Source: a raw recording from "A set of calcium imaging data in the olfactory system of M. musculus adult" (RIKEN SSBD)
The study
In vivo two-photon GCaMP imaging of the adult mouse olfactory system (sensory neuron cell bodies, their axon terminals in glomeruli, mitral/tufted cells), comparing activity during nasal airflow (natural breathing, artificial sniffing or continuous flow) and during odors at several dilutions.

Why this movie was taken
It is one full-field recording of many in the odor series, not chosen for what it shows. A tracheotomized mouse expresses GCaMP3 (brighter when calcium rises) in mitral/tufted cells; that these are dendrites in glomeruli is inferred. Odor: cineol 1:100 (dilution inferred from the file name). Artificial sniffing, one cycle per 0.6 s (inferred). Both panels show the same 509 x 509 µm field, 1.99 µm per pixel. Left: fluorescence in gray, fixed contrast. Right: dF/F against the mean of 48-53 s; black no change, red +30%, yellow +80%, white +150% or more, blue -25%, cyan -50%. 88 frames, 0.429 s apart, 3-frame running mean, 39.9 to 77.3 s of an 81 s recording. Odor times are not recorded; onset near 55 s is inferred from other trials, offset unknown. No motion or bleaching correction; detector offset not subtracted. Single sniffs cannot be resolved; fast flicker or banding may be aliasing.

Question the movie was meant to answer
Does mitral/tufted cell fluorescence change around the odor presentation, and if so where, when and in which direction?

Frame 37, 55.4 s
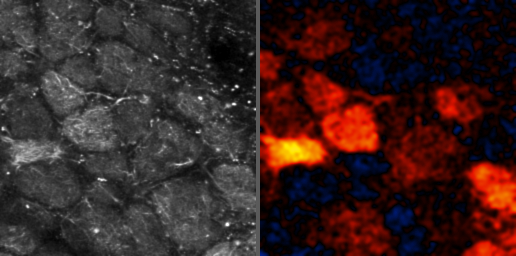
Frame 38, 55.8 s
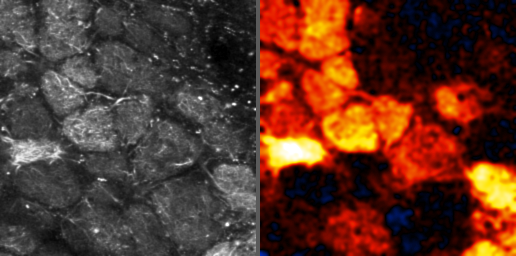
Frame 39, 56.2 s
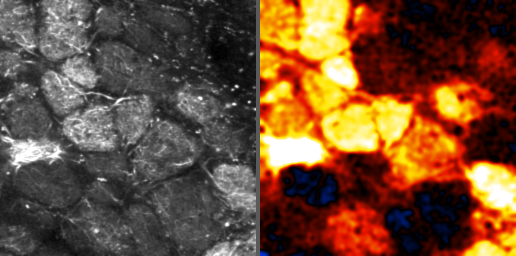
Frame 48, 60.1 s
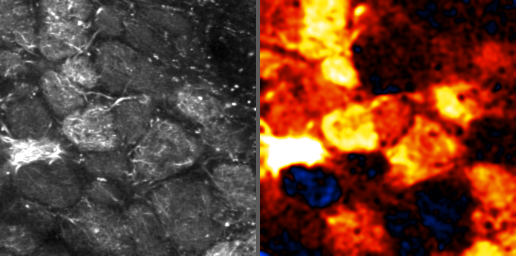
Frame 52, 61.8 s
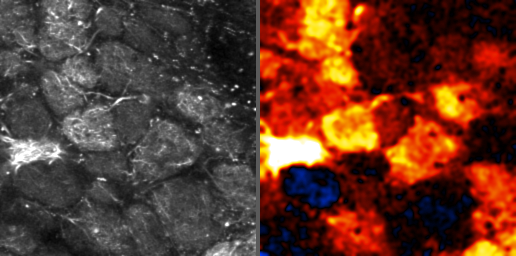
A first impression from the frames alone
Two touching glomeruli show opposite response strategies: one late, large and brief, the other early and sustained. Seen: the neighbour is near reference when the round glomerulus has already jumped (55.4 s). It overtakes it near +150% around 56.7 s, then falls to about +35% by 60.1 s and near reference by 64.0 s, while the round one stays above +50%. The border between them stays sharp. The notes report the same courses in two repeat trials. Established: glomeruli differ in receptor affinity, adaptation and presynaptic inhibition, and glutamate input to these cells is often adapting. Inference: a collapse this fast and complete beside a sustained neighbour is hard to attribute to odor delivery. It could come from strongly adapting receptors, GABA-B gating of that receptor's terminals, or strong feed-forward inhibition evoked by its own burst.

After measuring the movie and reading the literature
Touching glomeruli adapt at different speeds to cineol
During one long cineol exposure, two touching odor-processing units in one mouse's olfactory bulb light up less than half a second apart, but one fades almost completely within seconds while the other fades only partly, in all three trials examined.

The cause is untested here. No sensory-terminal, drug, dilution or blank recording was available, so these movies can show what two touching glomeruli do but not why.

What they do is clear in 3 of 3 trials from one animal. Mitral/tufted dendrites of the round glomerulus rise to +157% in the main movie and still stand at +69% at 64 s, with a width at half-height of 7.6 s. The glomerulus touching it rises higher, to +227%, falls to +49% by 60.1 s and +15% by 64 s, and has a width of 2.6 s. In the repeats the neighbour keeps 5 and 6% of its peak, against 44 and 46%. Quadrants agree, drift is at most 0.4 pixel, and display clipping, the detector offset and the running mean do not make the difference. Haze from surrounding tissue can account for the neighbour's small residue; removing it widens the contrast. My first haze subtraction failed because its reference region was bright.

Two parts of the claim need trimming. The neighbour is 0.22-0.25 s later at half-height in 3 of 3 trials, but with no lag at dF/F 1.0 and the same raw onset frame in one trial. The delay is below one frame. And the courses are not opposite: the round glomerulus also loses over half its peak, as do 10 or 11 of 14 regions. Seven of 14 keep 0.3 or less, and in each trial two or three of ten listed adjacent pairs differ more than this one. Latency does not significantly predict adaptation (p 0.30 or more). R2 is second earliest and brief, although the two latest glomeruli are both brief, which leans the first reader's way.

The likeliest explanation, at about 65%, is receptor-specific adaptation of sensory input passed on to the dendrites. In the nearest paper opened, Moran et al. (PMC8059884), glomeruli responding to one odorant adapt or persist, adaptation grows at high concentration, and mitral/tufted calcium follows glutamate. Against a simple version, response size does not significantly predict adaptation. Bulbar inhibition remains possible: ionotropic glutamate block reduced adaptation in many glomeruli in PMC8578712, and R2 undershoots after offset. GABA-B block there changed gain, not inhalation timing, which does not test adaptation over seconds. Falling odor delivery alone cannot explain the pair, but combined with a low-affinity receptor it is not excluded.

The source paper was not found, and the record holds no paper text. The file name suggests a supplementary figure I could not see. What remains new is only this pair with this odor. It would become interesting if sensory terminals of the brief glomerulus stayed active while its output collapsed.

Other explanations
1. Intrabulbar feed-forward or lateral inhibition evoked by the burst, about 20% as main cause. For: APV+NBQX reduced adaptation in many glomeruli in PMC8578712. Against: glutamate input already carries most temporal diversity. The neighbour's post-offset level (-0.024 to -0.043) is no lower than the round one's in 2 of 3 trials, so there is no specific undershoot; this is weak evidence. R2 does undershoot (-0.15 in main, -0.16 in Cineol_8), which could fit inhibition there.
2. GABA-B presynaptic gating, about 7%. For: known gain control. Against: block raised gain without changing single-inhalation dynamics; this does not test seconds-long adaptation.
3. Falling odor delivery, about 5%. For: 10-11 of 14 ROIs lose more than half their peak, and delivery was not measured. Against as sole cause: all 14 ROIs show a common fall at 67.4-69.1 s and a sustained neighbour. A declining concentration combined with a low-affinity receptor is not excluded.
4. Motion, focus, bleaching, running mean, display clipping or haze, about 3%. Against: checks. GCaMP3 nonlinearity may distort amplitudes and the size of the difference.

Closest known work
Nearest: PMC8059884 (Moran et al. 2021, passages opened). Same: glomeruli responding to the same odorant differ in onset latency and in adapting versus sustained course, with concentration dependence, and mitral/tufted calcium matches glutamate. Differs: other odorants, presentations of about 3-4 s, and no singled-out touching pair in the passages read. Left as new: only this pair, cineol, and a roughly 12 s response.
PMC8578712 (passages opened): GABA-B and ionotropic block. Differs: no cineol pair, mostly glutamate imaging.
PMC6768483 (passages opened): timing differences among sensory-input glomeruli in the first sniff, not adaptation.
PMC6597857, PMC6397951 and PMC4672005: abstract openings only, on inhalation-linked dynamics, glomerulus-specific onset latencies, and concentration and adaptation of mitral/tufted responses.
Lecoq et al. 2009 on peripheral adaptation: not in the open collection; known only from citation and title.

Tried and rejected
Motion or focus: drift 0.4 px or less. Display clipping: recomputed from gray. Detector offset: subtracting the 1st-percentile level leaves late/peak unchanged.
Running mean: undoing it keeps the onset order in 2 of 3 trials, same frame in Cineol_8; it cannot produce a width difference of seconds.
Haze: a first septum subtraction gave a meaningless neighbour late/peak of 0.92-1.30, because that ROI was as bright as or brighter than the neighbour (F0 45-50 against 39-46), not dim septum. Redone with dim pixels around the pair: the difference survives and grows.
Lag at dF/F 1.0: none in 3 of 3, against calling the neighbour simply 'late'.
Late-therefore-brief across 14 ROIs: not significant in any trial.
A check stopped with a script error in a suppressed ROI; rerun without it in checks.
ROIs and the 10 adjacent pairs were drawn by hand, so counts are descriptive.

